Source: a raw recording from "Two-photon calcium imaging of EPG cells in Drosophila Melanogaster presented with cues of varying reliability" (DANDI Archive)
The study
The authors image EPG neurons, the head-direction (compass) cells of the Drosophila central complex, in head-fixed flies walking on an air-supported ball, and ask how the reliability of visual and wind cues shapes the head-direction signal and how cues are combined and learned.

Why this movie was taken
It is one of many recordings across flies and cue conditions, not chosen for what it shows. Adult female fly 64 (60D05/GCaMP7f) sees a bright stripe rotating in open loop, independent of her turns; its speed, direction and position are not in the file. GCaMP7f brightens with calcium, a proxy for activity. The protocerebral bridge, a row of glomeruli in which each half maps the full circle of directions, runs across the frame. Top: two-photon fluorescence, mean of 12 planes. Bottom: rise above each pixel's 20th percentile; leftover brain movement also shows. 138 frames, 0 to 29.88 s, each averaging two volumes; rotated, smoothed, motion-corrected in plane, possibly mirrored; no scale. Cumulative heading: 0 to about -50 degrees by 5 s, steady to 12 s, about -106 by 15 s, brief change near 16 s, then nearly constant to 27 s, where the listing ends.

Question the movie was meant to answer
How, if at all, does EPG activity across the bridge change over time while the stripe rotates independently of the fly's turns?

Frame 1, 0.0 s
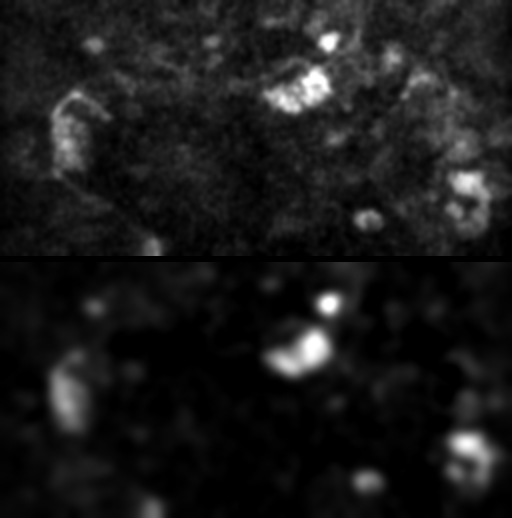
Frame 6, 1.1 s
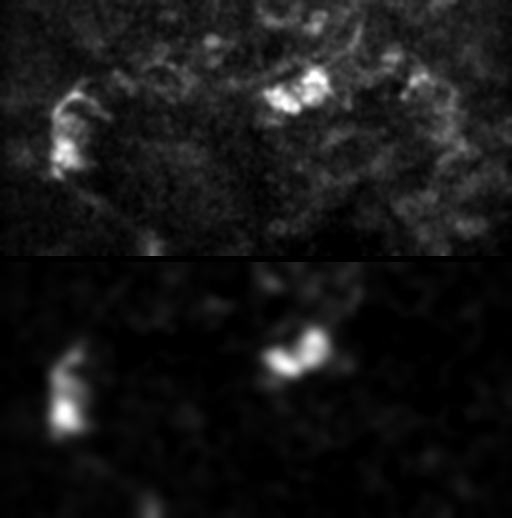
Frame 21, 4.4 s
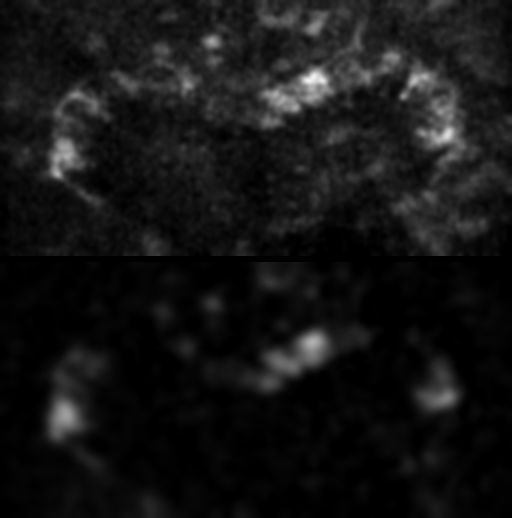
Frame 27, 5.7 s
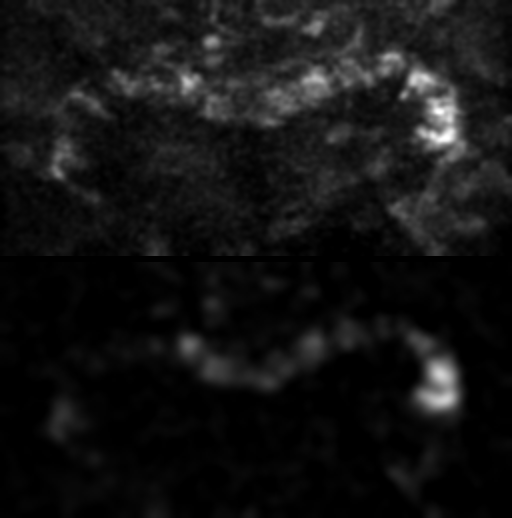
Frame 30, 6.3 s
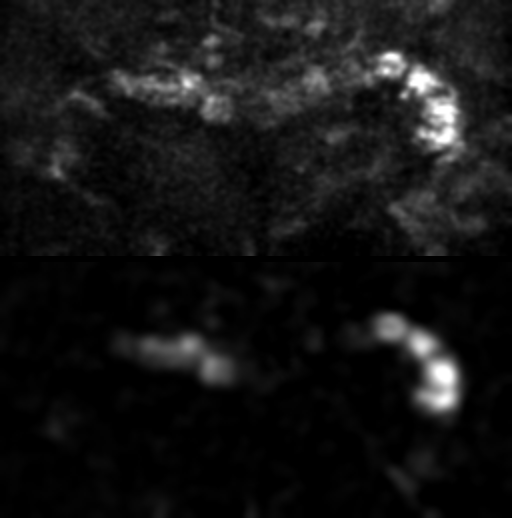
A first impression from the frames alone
The bump starts on the later lap schedule, then reverses and falls behind before catching up. Seen: the pattern at 0.0 s closely resembles those at 12.0 and 23.8 s, and the bump advances until about 2.4 s. By 3.3 s the outer of the two main inner glomeruli leads again, and the outer end lights only near 4.1 s. An 11.8 s period predicts about 2.6 s. By about 6 s the bump is back on schedule. The delay is therefore a backward step within the lap, not just a late start. My earlier guess was that her turning held the bump. A larger turn in the same listed direction at 13 to 14 s causes no such reversal, which weakens that guess. Alternatives are a pause or onset in the stripe's motion, or an old cue-to-compass offset that competes until the new visual drive wins.

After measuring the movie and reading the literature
Fly compass slips back, then rejoins the stripe
In one recording, a fly's compass signal followed a circling stripe for about two seconds, stepped back, lost its single clear peak for about a second, and then returned to the schedule it kept for the rest of the recording.

The tests that would settle the cause cannot be run here: the stripe's trajectory, ball data on the imaging clock, single planes and the fly's other blocks are missing. What follows is one event, with one related event among four other open-loop movies.

The first reader's description holds. The pattern repeats every 11.6-12 s, fitting a stripe at about 30 deg/s, a speed listed in Methods. For two seconds the bump matches later laps at the expected times. Then the outer of the two bright inner glomeruli, which had been fading, brightens again (521 to 742 raw units, 2.2 to 3.3 s) while its inner neighbour dims, with a matching change in the other half. Neither of the two later laps does this. The lag reaches about 100 degrees at 4.6-4.8 s and is gone by about 5.7 s, though its maximum depends on the decoder.

The catch-up is not a smooth forward slide. In five consecutive frames (4.6-5.5 s), and in no others of 138, a single bump position fits poorly (11-29% error); two fit to about 2%. The backward part grows until about 5.2 s and then falls, beside a forward part still 40-50 degrees behind schedule. Each frame averages two volumes, too short to produce a one-second mixture, but slow calcium decay after an abrupt jump could prolong one. Averaging 12 planes hides focus changes, and non-bridge regions dim by 3-19% around 5 s, so a small focus contribution remains possible.

In the same fly, with the stripe going the other way, the bump steps back near 21 s during strong listed turning and returns to schedule. That slip is not at trial start, which weakens the idea of an old offset, as does the correct starting offset here. It does not reproduce the second-long split. No other fly shows a clear case; two lock too poorly to test.

I favour a momentary slip of visual anchoring, in which an internally held or self-motion-driven position competes with vision, at about 45%. The cause is untested. Against turning: heading changed about 16 degrees while the lag grew about 100, a larger turn at 13-15 s caused no slip, and bump and turning speeds are otherwise uncorrelated in this movie. Heading may not align with imaging. A stripe pause and jump is not excluded.

Extended Data Fig. 7 of the source covers this stimulus but could not be seen. PMC9729112 already reports imperfect tracking of an open-loop bar and attributes it to conflict with self-motion. Only the time course of this slip is left as new.

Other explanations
1. Stripe pause, backward step or display jump (about 20%). For: stripe position is missing, and a jump with slow calcium decay could mix old and new patterns for about a second. Against: the bump is on schedule at 0-2 s, and the backward component grows for about 1.5 s beside a forward one.
2. Old cue-to-compass offset from the previous block (about 15%). For: first lap only. Against: starting offset equals the final one; the same fly slips late in another trial.
3. Stripe passing where it is poorly seen, so the bump drifts (about 10% alone, or a contributor). For: vector length dips at this phase in later laps (about 15 and 27 s), and PMC9729112 treats a cue behind the fly as unseen. Against: 0 of 2 later laps slip there; that dip may reflect the decoder at the bridge's wrap.
4. Focus change or brain movement (about 5%; contribution to the dimming not excluded). For: landmarks dim 3-19%. Against: matching backward change in both halves, in-plane shift at most 0.4 px.
5. Indicator decay alone: cannot make the outer glomerulus rise again at 2.2-3.3 s, but could prolong the mixed state after a jump.

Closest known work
Nearest: PMC9729112 (opened by keyword). It rotates a bar in open loop while imaging EPG and says the bump often does not track accurately, probably because imposed rotation conflicts with self-motion signals. Same: cells, stimulus type, tracking failure, proposed cause. Different: ellipsoid body, about 18 deg/s, mutual information per cycle. Left as new: only the time course of one slip (backward step, about 1 s without a single peak, return to the same offset).
PMC12321575 (opened, source): cue shifts with follow or no-follow outcomes; not this event.
PMC5440168 (opened by keyword): turn-selective cells move the bump in darkness; states that cue jumps can reset the bump, citing Seelig and Jayaraman 2015 and Kim 2017, which I could not open.
PMC12724720 (opened by keyword): learned visual tethering; different question.
PMC10060160 (search result only): rodent drift and reorientation; not opened.
Ids tried from memory, not in the open collection: PMC4704792, PMC7753972, PMC6320684; they may show it.

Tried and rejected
Late stripe onset as sole cause: rejected, 0-2 s is on schedule. Turning as a simple gain on bump speed: no correlation in the main movie after 6.5 s, time-base dependent in rec_15982069. Turn sign from the closed-loop fly: agrees with the slips but weak (r 0.38 over 20-59 s, 0.12 over 38-59 s) and another fly, not relied on. Trial-start unlocking as a general effect: windowed locking is low at first in rec_15982104 (0.32 against about 0.75 later) but 0.92 from the start in rec_15982069. My earlier statements that landmarks change little, that the forward component is near schedule, and that the old one fades throughout did not survive the check.

